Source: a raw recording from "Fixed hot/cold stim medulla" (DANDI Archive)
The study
The authors use two-photon calcium imaging in live larval zebrafish, while the water flowing past is warmed and cooled, to ask how medulla neurons represent hot and cold stimuli.

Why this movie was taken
It is one of many recordings; optical planes were imaged one after another, each during its own run of the same sequence of about 18 min. This is plane index 9 of fish 94 (5 days post fertilisation, nac -/-; Elavl3-H2B:GCaMP6s), aimed at the medulla; neighbouring regions may be included. One grey panel: each small spot is a neuronal nucleus, brighter when its neuron is active. Approximate water temperature: 24.8 °C at 0 s; cools to 19.3 (32-81 s); warms to 25.0 (81-109 s), 30.2 (140-166 s); cools to 28.7 (166-198 s); warms to 33.0 (198-227 s), drifts to 32.0 by 311 s; cools to 19.3 (311-417 s); warms to 24.5 (499-544 s), 31.4 (626-665 s); cools to 25.7 (734-811 s), drifts to 24.4, cools to 18.9 (871-928 s); warms to 27.9 by 1012 s; cools to 25.5 (1024-1053 s); warms to 28.0 by 1068 s. Frames are 6.3 s averages (171 frames), hiding faster events; 0.893 µm pixels, lightly smoothed, fixed contrast, no motion or bleaching correction. Focus may drift; orientation may be rotated or mirrored.

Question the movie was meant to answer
Does nuclear calcium signal in this plane change with water temperature, and if so, where and when?

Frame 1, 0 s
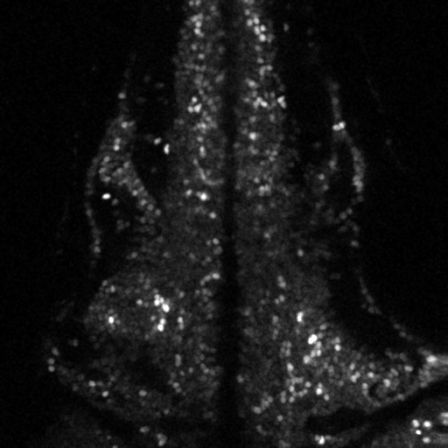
This is the hindbrain of a live larval zebrafish, with two halves of neurons flanking a dark, nucleus-poor midline. The tissue narrows at one end, probably toward the spinal cord, and widens at the other, probably into rostral hindbrain. Outside the brain, strands and clusters of labelled nuclei lie along both flanks; some are probably cranial sensory ganglia.

In larval zebrafish, sensory neurons of the trigeminal and other somatosensory ganglia detect skin temperature and pass it to hindbrain circuits, which shape swimming through reticulospinal neurons. When these neurons fire, calcium enters and spreads to the nucleus, where H2B-GCaMP6s brightens within seconds and fades more slowly. Warming and cooling will test whether medulla neurons follow absolute temperature, its rate of change, or only one direction. Repeated ramps can separate thermal responses from spontaneous or movement-related firing.

At about 24.8 °C, before the first cooling, most nuclei are dim, while a scattered minority shine strongly, including paired patches in the wider hindbrain and neurons along the narrow medulla. Those cells may be active, but higher indicator expression or better focus would look the same. The halves are unevenly represented, possibly because the plane is tilted, so left–right differences here are not evidence of lateralised activity.

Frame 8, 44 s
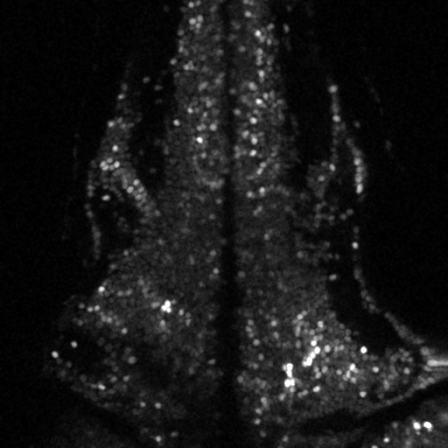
The first seconds of cooling have not yet recruited medulla neurons in any clear, widespread way. Most of the turnover in bright nuclei came before cooling began at about 32 s, and was fastest in the first 13 s. Over that time nuclei appeared and vanished in the hindbrain and in the tissue beside it, while the contours of the lateral strands and cavities changed. This coordinated change probably means the brain shifted slightly in depth, bringing different cells into focus. Some calcium changes may be hidden within it.

Once the plane settled, the two bright clusters in the fuller half of the wide hindbrain stayed strong from 25 to 44 s, across cooling onset. These neurons may be tonically active or simply express more indicator; neither possibility requires cold. A few nuclei beside the midline in the same half look brighter by 38–44 s. They could be early cold responders, but residual drift or spontaneous firing fits equally well, and the slow nuclear signal may lag behind firing.

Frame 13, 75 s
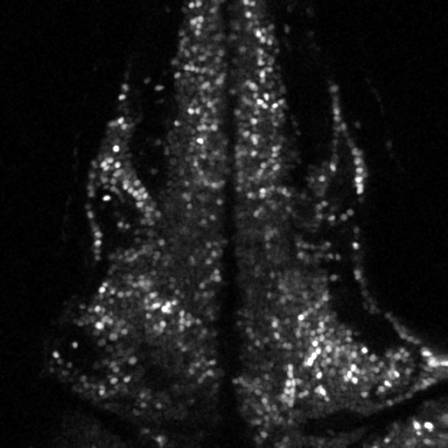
Cooling is now accompanied by a gradual, widespread rise in nuclear signal, the first change here that could be a cold response. The fuller half is already brighter by 44 s and the medulla by 50 s, under 20 s after cooling began. By 75 s mean signal is up by roughly a fifth to a half over the pre-cooling level in the medulla, in both halves of the wide hindbrain and in the presumed ganglia, most noticeably around the bright cluster in the sparser half. A build-up lagging cooling onset would suit neurons that follow falling or low temperature, with slow nuclear calcium adding to the delay.

Drift is a serious explanation for part of it. An oblique row of nuclei emerges in the fuller half, lateral to the steady chain. A compact bright cluster there, already intense before cooling, lengthens into a column as its core begins to dim. Nuclei in the lateral strands sharpen too, as if cooling were moving the tissue in depth. Several very bright nuclei hold steady, which argues against uniform brightening of the indicator in the cold, although saturation could hide it.

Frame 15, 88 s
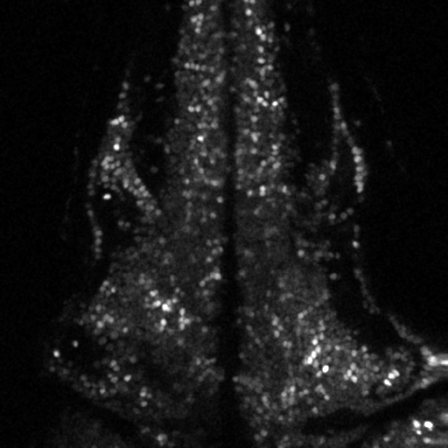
As cooling gives way to warming at about 81 s, the widespread rise in nuclear signal reverses. Nuclei dim slightly by 82 s and clearly by 88 s, in both halves of the wide hindbrain and along the medulla. Neurons driven by falling temperature would stop firing at this turn, and slow clearance of nuclear calcium would give this kind of fade; the water is still cold, so absolute temperature explains it less well.

Drift remains a strong rival. The oblique row that emerged during cooling fades, and nuclei in the lateral strands dim too, as if the tissue were settling back in depth. The column was intense before cooling and had begun to lose its core by 75–82 s, before warming, so its loss by 88 s is not a clean end to a cooling response.

Not every cell follows. In the fuller half, one nucleus beside the steady bright chain becomes conspicuous only at 88 s, while its dimmer neighbour stays visible, and a few nuclei beside the midline in the sparser half also brighten. They could be early warming responders, but a single averaged frame cannot exclude spontaneous firing or refocusing.

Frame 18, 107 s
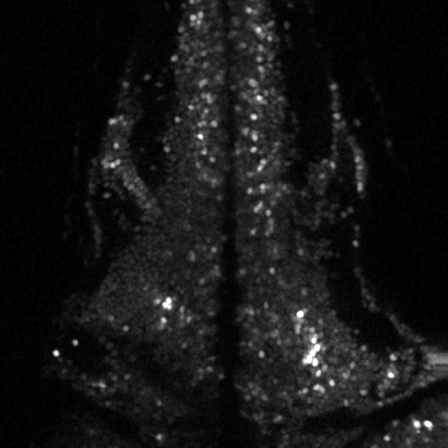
The brain appears to be shifting in depth again as the water warms from about 19 toward 25 °C, so most of this turnover cannot be read as a thermal response. Scattered bright neurons in the sparser half give way to a smooth mosaic of dim, tightly packed nuclei, which looks like a different cell layer. Nuclei in the lateral strands and an isolated cell beside them blur or fade over the same interval, mostly by 101 s. Loss of cold-driven firing may contribute to the dimming but cannot be separated from this shift.

The candidate warming responder beside the bright chain peaks around 88–94 s and is clearly weaker by 107 s, while warming continues. That weakens the case for sustained warmth coding, leaving a brief onset response or a pass through focus. A neighbouring chain nucleus, another nearer the medulla, and a short file near the midline brighten by 101 s and persist. They could be warming-activated, though newly focused cells would look alike. The chain and the sparser half's bright cluster have stayed bright through cooling and warming, so neither needs falling temperature; the compact column has been lost.

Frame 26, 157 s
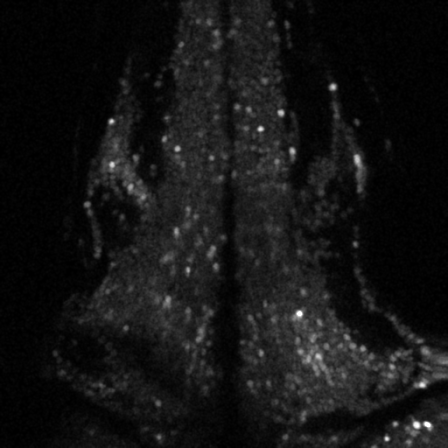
Renewed warming from about 140 s coincides with the largest loss of nuclear signal so far, but the tissue is probably moving through the focal plane. During the preceding hold near 25 °C, medulla and lateral ganglion nuclei had become brighter or sharper by 126–132 s. The sparser half did not share that rise, unlike the change at 75 s, which involved every region, so the two are not equivalent and the cold reading at 75 s is not undone by it.

By 151 s the medulla and the fuller half's bright chain have dimmed, and by 157 s the chain and the sparser half's cluster are largely gone, having stayed bright through earlier cooling and warming. Elongated, oblique nuclei emerge near the midline in the sparser half, as expected if different cells enter focus or tissue moves during averaging. A bright pair in the neighbouring region stays bright, arguing against uniform thermal dimming of GCaMP6s. Warming could still be silencing some neurons. A few isolated medulla nuclei brighten at 157 s as the water passes 28 °C, including one at each lateral edge of the medulla. They were dark until then and could be warm-activated, but the shift could also have brought them into focus.

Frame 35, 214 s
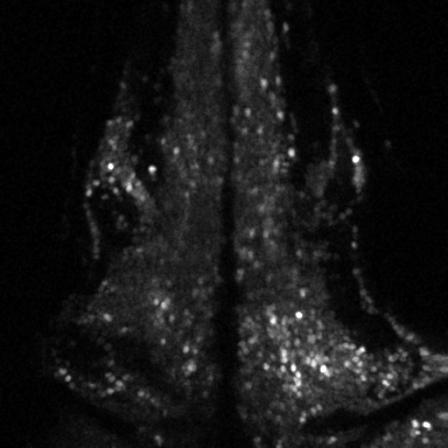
The strongest candidate heat response so far comes at 163 s, as warming nears 30 °C. A row of neurons along the lateral edge of the fuller half flares, together with cells in the presumed ganglion beside the sparser half. Several of the edge nuclei were already in view but dim at 157 s, so calcium influx explains this better than refocusing alone. Most have faded by 176 s, with the water only slightly cooler, which suggests a transient burst rather than sustained warmth coding. Streaked nuclei elsewhere at 163 s hint at movement, so firing tied to a swim or struggle, perhaps heat-provoked, remains possible.

Other neurons behave more like warmth followers. The neuron at each lateral edge of the medulla that appeared at 157 s peaks at 163 s and, though it flickers, stays well above its earlier level to 214 s. An isolated cell beside the sparser half's ganglion brightens from 157 to 176 s, weakens around 188–194 s as the water cools toward 29 °C, and strengthens again by 207–214 s with warming. Depth may move with temperature, so refocusing could mimic this. Bright nuclei in the fuller half at 176 and 214 s, less evident in between, are less secure; they lie near the earlier column but do not match its cells.

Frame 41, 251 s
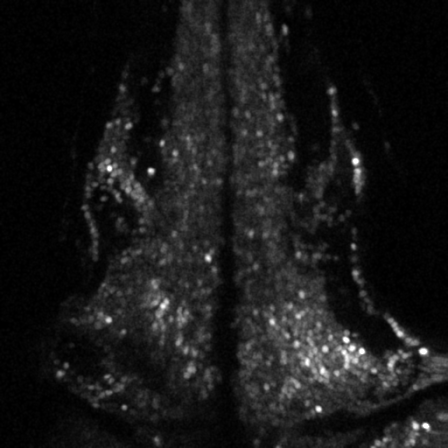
The second warming ends with a brain-wide rise in nuclear signal, the clearest heat-associated change so far. From 214 to 232 s, as the water reaches 33 °C, mean signal climbs by about a quarter in the medulla, a third in the sparser half and its presumed ganglion, and a tenth in the fuller half, which keeps rising to 245 s. It then declines in the medulla while the water stays hot. Such an average depends less on which cells are in focus than any single nucleus does, so warming-driven firing with adaptation is plausible, though individual cells differ.

A strand of labelled cells outside the brain beside the fuller half shows this well. These cells are dim at 214 s, brighten from 220 to 232 s, and stay bright at 251 s as the water drifts down. Together with the bright cell at the strand's lateral end, they fit heat-driven firing with slow nuclear calcium clearance. If these are sensory ganglion neurons, they could carry heat input to the hindbrain, but their identity is unproven and a local depth shift could also bring them into focus.

The medulla-edge neurons and the isolated cell beside the ganglion also stay bright. By 251 s the nuclear pattern has rearranged in the fuller half, so drift still confounds single cells there. One bright nucleus beside the midline at 251 s is too brief to assign to temperature.

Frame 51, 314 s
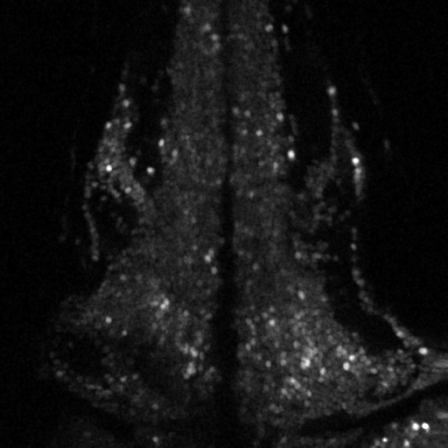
Heat near 32–33 °C holds some neurons active while others adapt. The strand beside the fuller half dims by 264–270 s and stays dim while the water cools by only about 1 °C; its response lasted only about 30–40 s. It therefore fits adapting neurons, or ones driven by warming itself, although a local depth shift remains possible. The paired medulla-edge neurons and the isolated cell beside the sparser half's ganglion do not follow it. They fluctuate, but return repeatedly to strong signal through 302–314 s, as neurons reporting sustained warmth would.

The bright edge neurons of the fuller half fade by 264 s, as a different nucleus flares nearby and then subsides by 283 s. The midline nucleus rises and falls repeatedly, peaking again at 302 s, so spontaneous firing or changing focus explains it better than temperature.

Nuclei streak in both halves at 283 s, and a column appears briefly at 295 s, both pointing to tissue movement. Much of the hindbrain and medulla is dimmer by 314 s, but cooling began only about 3 s earlier, too recently to credit. One medulla-edge neuron, on the fuller side, stands out against this dimming.

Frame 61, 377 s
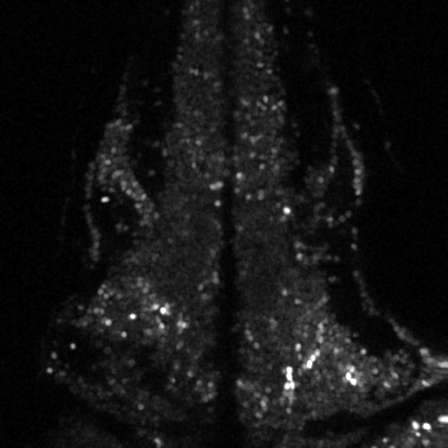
The second cooling brings a compact set of neurons in the fuller half of the wide hindbrain to strong signal. A few of these nuclei brighten by 333 s, and by 346 s a short column and an oblique row shine strongly and stay bright through 377 s. The same cells were just as bright at 12–31 s, in steady water before the first cooling, and the row, which is the earlier bright chain, stayed bright through warming to about 145 s. They therefore do not need falling temperature. The water here is still near 28 °C at 346 s, so they do not need cold either.

Drift is at least as good an explanation: both groups change shape, while tightly packed nuclei sharpen in the medulla and lateral strands, suggesting that cooling again shifts tissue depth, toward the layer seen early in the recording.

The warm-associated cells switch off in turn. The medulla-edge neurons on both sides flicker until about 358 s and are dark by 364 s, near 26 °C; the isolated cell beside the ganglion lasts to 358–364 s. Several neurons along the sparser half's lateral side brighten later, at 364–377 s. A lone nucleus near the fuller medulla's base is bright at 377 s, too recently to interpret.

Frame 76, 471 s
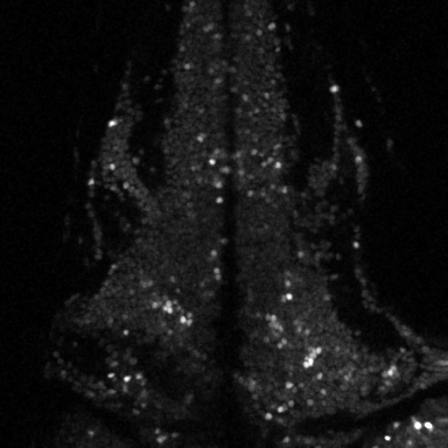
The wide hindbrain and medulla reach their most widespread activity of this ramp in the last phase of cooling, then quieten although the water stays near 19 °C. The rise starts around 377–383 s, as the water falls below about 24 °C, and not during the earlier cooling from 32 °C. Neurons in both halves brighten by 390–408 s, especially the sparser half's cluster, and many medulla nuclei stand out until about 427 s. Cooling stops at 417 s. The fuller half's column has clearly dimmed by 427 s, and the broader signal falls through 440–471 s. With no warming to silence them, these neurons probably respond to cooling within the cold range, or adapt to cold; slow nuclear calcium clearance would stretch the decline.

The oblique row outlasts the column and is still bright at 471 s. A few lateral neurons in the sparser half brighten around 427–440 s, during the cold hold, and could be late cold responders.

Drift still limits this reading: by 471 s the medulla and lateral strands show different nuclei in a smoother mosaic, so part of the late loss is probably refocusing. The flare at the fuller medulla's base, strongest at 377 s, faded gradually through 408–427 s.

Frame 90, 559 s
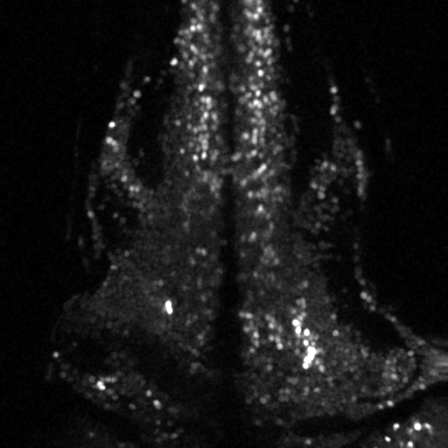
The brain probably moves back into a depth where bright medulla neurons lie, about 15 s after warming ended and with the water near 25 °C. Dense longitudinal bands of neurons stand out on both sides of the midline at 559 s, from a dim mosaic at 547 s that had begun to change by 553 s. Much the same bands were in view at 119–132 s, also near 25 °C. The fuller half's oblique row shines again, but the compact column does not. Streaked nuclei near the medulla's base and altered lateral strands show that the tissue moved, so newly focused cells must contribute. A brainstem burst tied to swimming or struggling could add to the brightness and could itself have moved the tissue.

The earlier change is quieter. In the cold hold, the sparser half's cluster and the oblique row stay bright to 503 s, and the column partly returns at 483–503 s with no temperature step. After warming starts at 499 s the cluster, row and column dim, by 515–521 s and more clearly by 528 s, as do many medulla nuclei, while the lateral strands change less. These neurons could be cold-maintained and released by warming, though a small depth shift within the brain remains possible.

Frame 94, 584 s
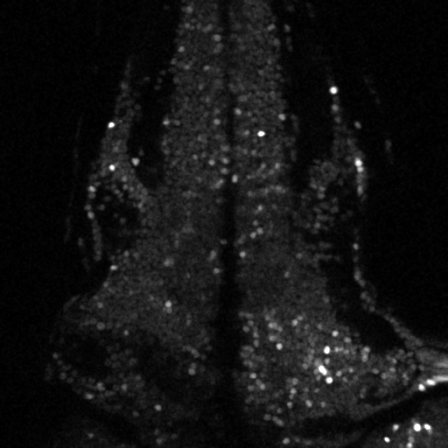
Medulla neurons probably did not fall silent here. The brain most likely moved back in depth, taking the bright bands out of focus. Water is holding near 25 °C, so no thermal step explains the loss. The longitudinal bands keep nearly the same pattern from 559 to 572 s. At 578 s they are weaker and overlap with other nuclei, and by 584 s a dim, tightly packed mosaic has replaced them, resembling the one at 547 s. Falling nuclear calcium would dim the same cells gradually, whereas here different cells emerge as the bands disappear, including a small one beside the sparser half's lateral strand; the isolated cell seen there during the heat stays dark. In the wide hindbrain, the sparser half's bright pair fades and the fuller half's oblique row gives way to a more lateral cluster.

One medulla nucleus and one in the sparser half's strand stand out only at 584 s. They may be firing, or newly in focus.

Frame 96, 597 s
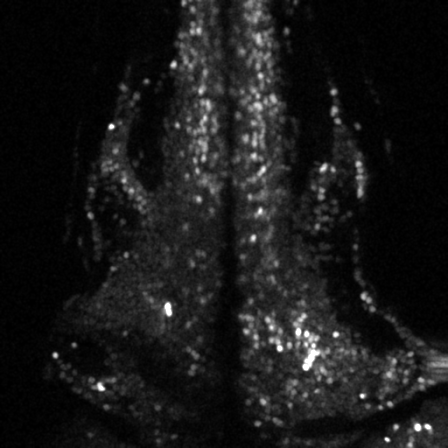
The brain has probably moved back to the depth where the medulla's bright longitudinal bands lie, so their return is not a thermal response: the water is still near 25 °C and warming has not resumed. At 591 s the dim mosaic blurs into faint bands, and the fuller half's lateral cluster and oblique row are visible together, as expected if averaging spans a shift between depths. By 597 s the bands are strong on both sides, the row has replaced the cluster, and the sparser half's bright pair is back. This reversal supports the depth-shift reading of 559–584 s. In other larval zebrafish work, hindbrain neurons of similar form lie in a series of columns [PMC4978520], which could explain the pattern.

The shift is uneven, since bright cells in the neighbouring region barely change. The medulla nucleus that stood out at 584 s weakens at 591 s and is lost by 597 s, so it was probably refocusing or a brief event. Swimming or changing body tone may move the tissue, and some firing could be hidden within these changes.

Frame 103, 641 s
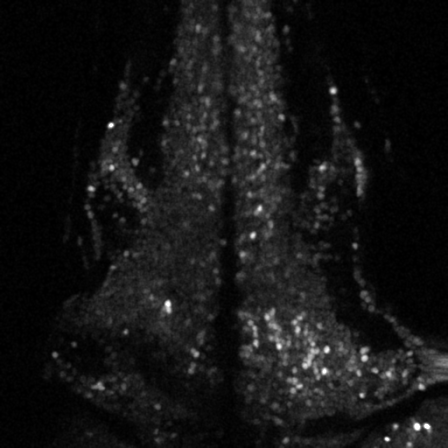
The brain appears to keep shifting between depths, and the medulla shows no clear response to the first 15 s of renewed warming. Medulla bands and the fuller half's oblique row dim at 603–609 s with water steady near 25 °C, recover by 616 s, dip again at 622 s, are strong through warming onset at 626 s, then dim at 641 s. Because similar losses occurred without warming, the latest one cannot be called heat suppression. The small cell beside the sparser half's strand and the strand nucleus, both seen at 584 s, also reappear by 641 s, so that nucleus was probably refocused rather than firing.

A short file of neurons beside the oblique row is a better candidate for real activity. It flares at 609 s, lingers at 616 s after the depth recovers, and is much weaker at 641 s. This fits a brief burst with slow calcium clearance, perhaps spontaneous or movement-linked, since it preceded warming. A lateral pair in the fuller half is brighter at 641 s, but the same pair stood out at 584–591 s in steady water, so it marks a depth or spontaneous firing better than warming.

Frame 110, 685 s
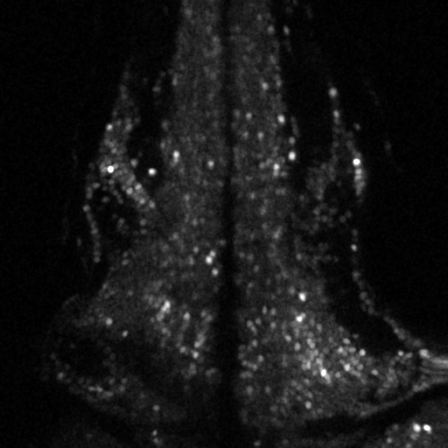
Neurons at both lateral edges of the medulla brighten together as the water passes about 28 °C, repeating their first heat response. They are dark through 641 s, at about 27 °C, rise by 647 s and stay strong to 685 s. The isolated cell beside the sparser half's ganglion follows by 653 s and is brighter still by 666 s. It had stayed dark through every depth change at 559–634 s, so refocusing of that kind does not readily explain it. Warm-activated neurons are the better reading, although depth shifts again as the water climbs.

The rest of the medulla shows no clear collective response. The bands give way by 653 s to sparse nuclei scattered through a dim mosaic, too abrupt a change of pattern to call suppression. One nucleus in the fuller half's strand also stands out by 653 s.

One neuron beside the midline in the sparser half is bright at 659 s, lost at 672 s, and bright again at 678 s; by 685 s a tight group of about three is bright. Its coming and going fits bursts or a changing focus better than accumulating heat. The fuller half's lateral neurons peak at 678 s and soften by 685 s. Of the lateral pair seen at 641 s, one fades by 685 s while the other stays strong.

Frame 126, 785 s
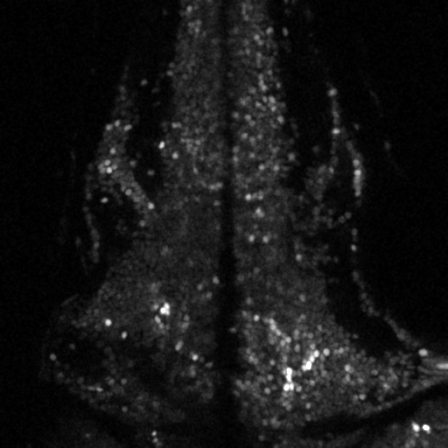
Cooling from about 734 s dims the brain overall, yet the fuller half's short column and oblique row brighten. Both groups are visible but modest at 754 s, the row brightens by 766 s, and both are intense by 785 s, about 50 s into the ramp, with the water still near 28 °C. Falling temperature could recruit them, but the same cells were intense at 12–31 s in steady water. The plane also comes to resemble the view at 377 s, so a depth that shifts with cooling explains them at least as well. Many neighbouring nuclei hold steady or soften from 754 to 766 s, which leaves some room for local calcium entry. The sparser half's cluster also brightens by 785 s.

Mean signal in the medulla and the fuller half had crept up during the hot hold to about 716–722 s; it falls once cooling starts. No widespread cold-like rise occurs while the water remains above 27 °C. The isolated cell beside the sparser half fades by 785 s, as expected of a warmth-driven neuron, although more nuclei emerge in the fuller medulla at the same time.

The midline trio dims by 691 s, partly returns at 704 s and is lost by 716 s, although the water stays near 31 °C; one member flickers again at 729 s. It therefore fits repeated bursts or changing focus rather than sustained heat coding.

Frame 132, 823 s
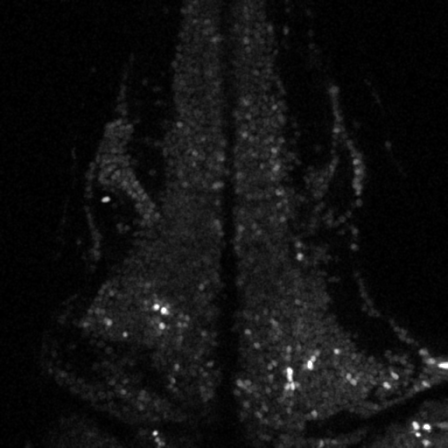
The fuller half's column and oblique row stay bright through the rest of cooling, then begin to diverge after the fast ramp ends near 25.7 °C at about 811 s. The row's inner nuclei hold to 810 s and then weaken, leaving mainly one bright neuron by 823 s, while the column's core stays bright. Slow nuclear calcium clearance could sustain it, as could the water's continuing slow cooling. This reverses the order at 427–471 s, so the row outlasting the column is not a reliable difference between them.

The warm-associated neurons at both edges of the medulla go dark by about 804 s, as the water drops through 27–26 °C, much as they did in the previous cooling. Other neurons decline too: the row's lateral neighbours fade by about 804 s, and a second file nearer the midline dims gradually to 823 s. The medulla as a whole also dims, so cooling that stops above 25 °C does not produce the broad recruitment seen in colder water.

Depth again limits the reading. By 817–823 s the sparser half's ganglion and the medulla become smoother mosaics, and the sparser half's cluster resolves into separate nuclei. A cell in the cavity beside that ganglion strengthens, as it did in both earlier coolings; this is not the isolated warm-associated cell, which is dark. Either cooling drives it or cooling brings its depth into focus.

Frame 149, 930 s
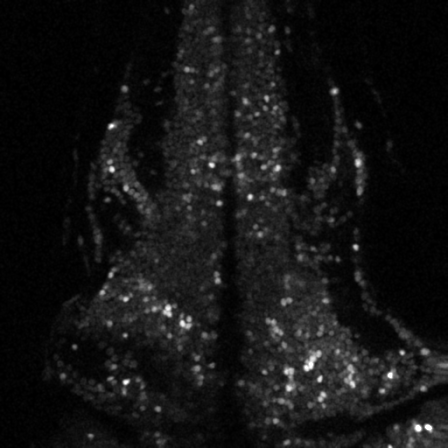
Cooling from about 24.4 to 18.9 °C recruits neurons across the wide hindbrain and medulla, the third time widespread activity has built up as the water became cold. Overall signal changes little from 823 to 861 s, during slow cooling. By 892 s, about 20 s into the ramp, nuclei brighten in both halves, and the rise continues to 930 s, most clearly in the sparser half's cluster, the fuller half's lateral groups and the mid-medulla, reaching about a third above its starting level. Cooling from 31.5 to 25.7 °C brought no such rise, so the wider population probably needs water below about 24 °C while it is still falling.

The column behaves differently. It weakens by 848 s and recovers by 867 s, before the fast ramp, then fluctuates but stays bright to about 923 s, while the row gains members. The two do not simply scale with cold.

Depth shifts by 880 s, when the cavity cell beside the sparser half's ganglion is fading and the column changes form. Many nuclei then brighten in place, favouring calcium entry, although nuclei in the lateral strands also sharpen by 930 s. A few neurons in the sparser half's ganglion flare at 861 s, before the fast ramp, so cold need not have triggered them.

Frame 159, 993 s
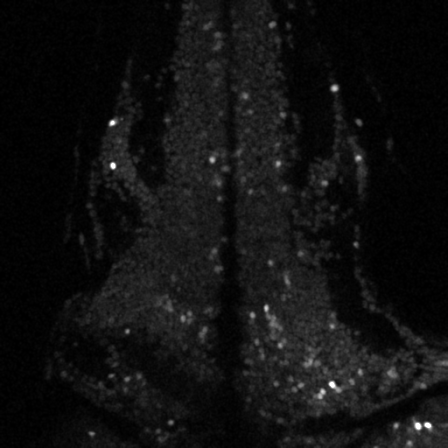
Neurons across the wide hindbrain and medulla begin to lose their cold-associated activity while the water is still held near 18.5 °C. The ramp bottoms at about 928 s and warming does not start until about 974 s, yet signal falls by a tenth to a quarter between. The fuller half's column fades first, by 942 s. Its compact oblique group and the sparser half's cluster fade more slowly, together with many medulla nuclei, through 961–980 s. The same cells dim in place, so falling nuclear calcium is likely. Neurons following falling temperature, or adapting to cold, fit this better than release by warming, which can only add to the loss after 974 s.

The further loss at 993 s is different: nuclei are displaced slightly along the body axis and a smooth, dim mosaic replaces many of them, so the brain has probably shifted in depth. The bright pair that appears then in the fuller half could be warming-activated or newly in focus.

One neuron in the presumed ganglion beside the sparser half brightens from about 923 to 942 s and stays bright across the shift as its neighbours dim. This suggests cell-specific activity, though its thermal trigger is unclear: it was also bright throughout the earlier heat and dim in between.

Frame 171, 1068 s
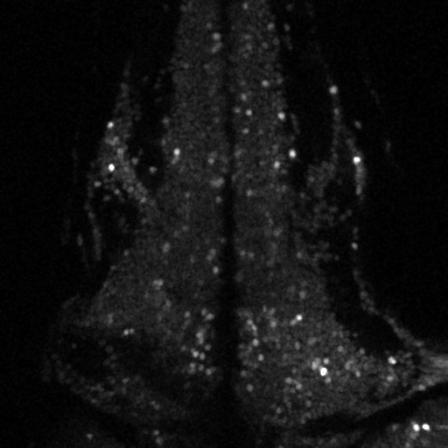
The paired neurons at the medulla's edges again follow warmth. Dark while the water was cold, they brighten together by 1024–1030 s, at 28 °C, dim on both sides at 1043–1055 s as it cools to 25.5 °C, and return by 1068 s as it warms to 28 °C. This matches their switching near 27–28 °C in both earlier hot periods. Their joint flicker could still reflect movement-linked input or depth changing with temperature.

Neurons in the fuller half become active before the brief cooling. A file nearest the midline, a second file beside it and an edge neuron are already brighter by 1018 s, with the water near 28 °C. The compact column and row of earlier ramps stay dim throughout, so cooling from 28 to 25.5 °C did not recruit them here. Two lateral neurons are rising at 1018 s and intense by 1024 s, as cooling is only starting, and stay bright at 1043 s. One then weakens after 1055 s and is lost by 1068 s, while the other persists. The same pair stood out at 584 and 641 s in steady or warming water, so a cooling trigger is unlikely.

A short file in the sparser half, near the medulla's base, flares at 1005 s during warming and fades in place over about 50 s, fitting a burst with slow calcium clearance. The 993 s pair loses prominence by 1005 s, arguing against sustained warmth coding.

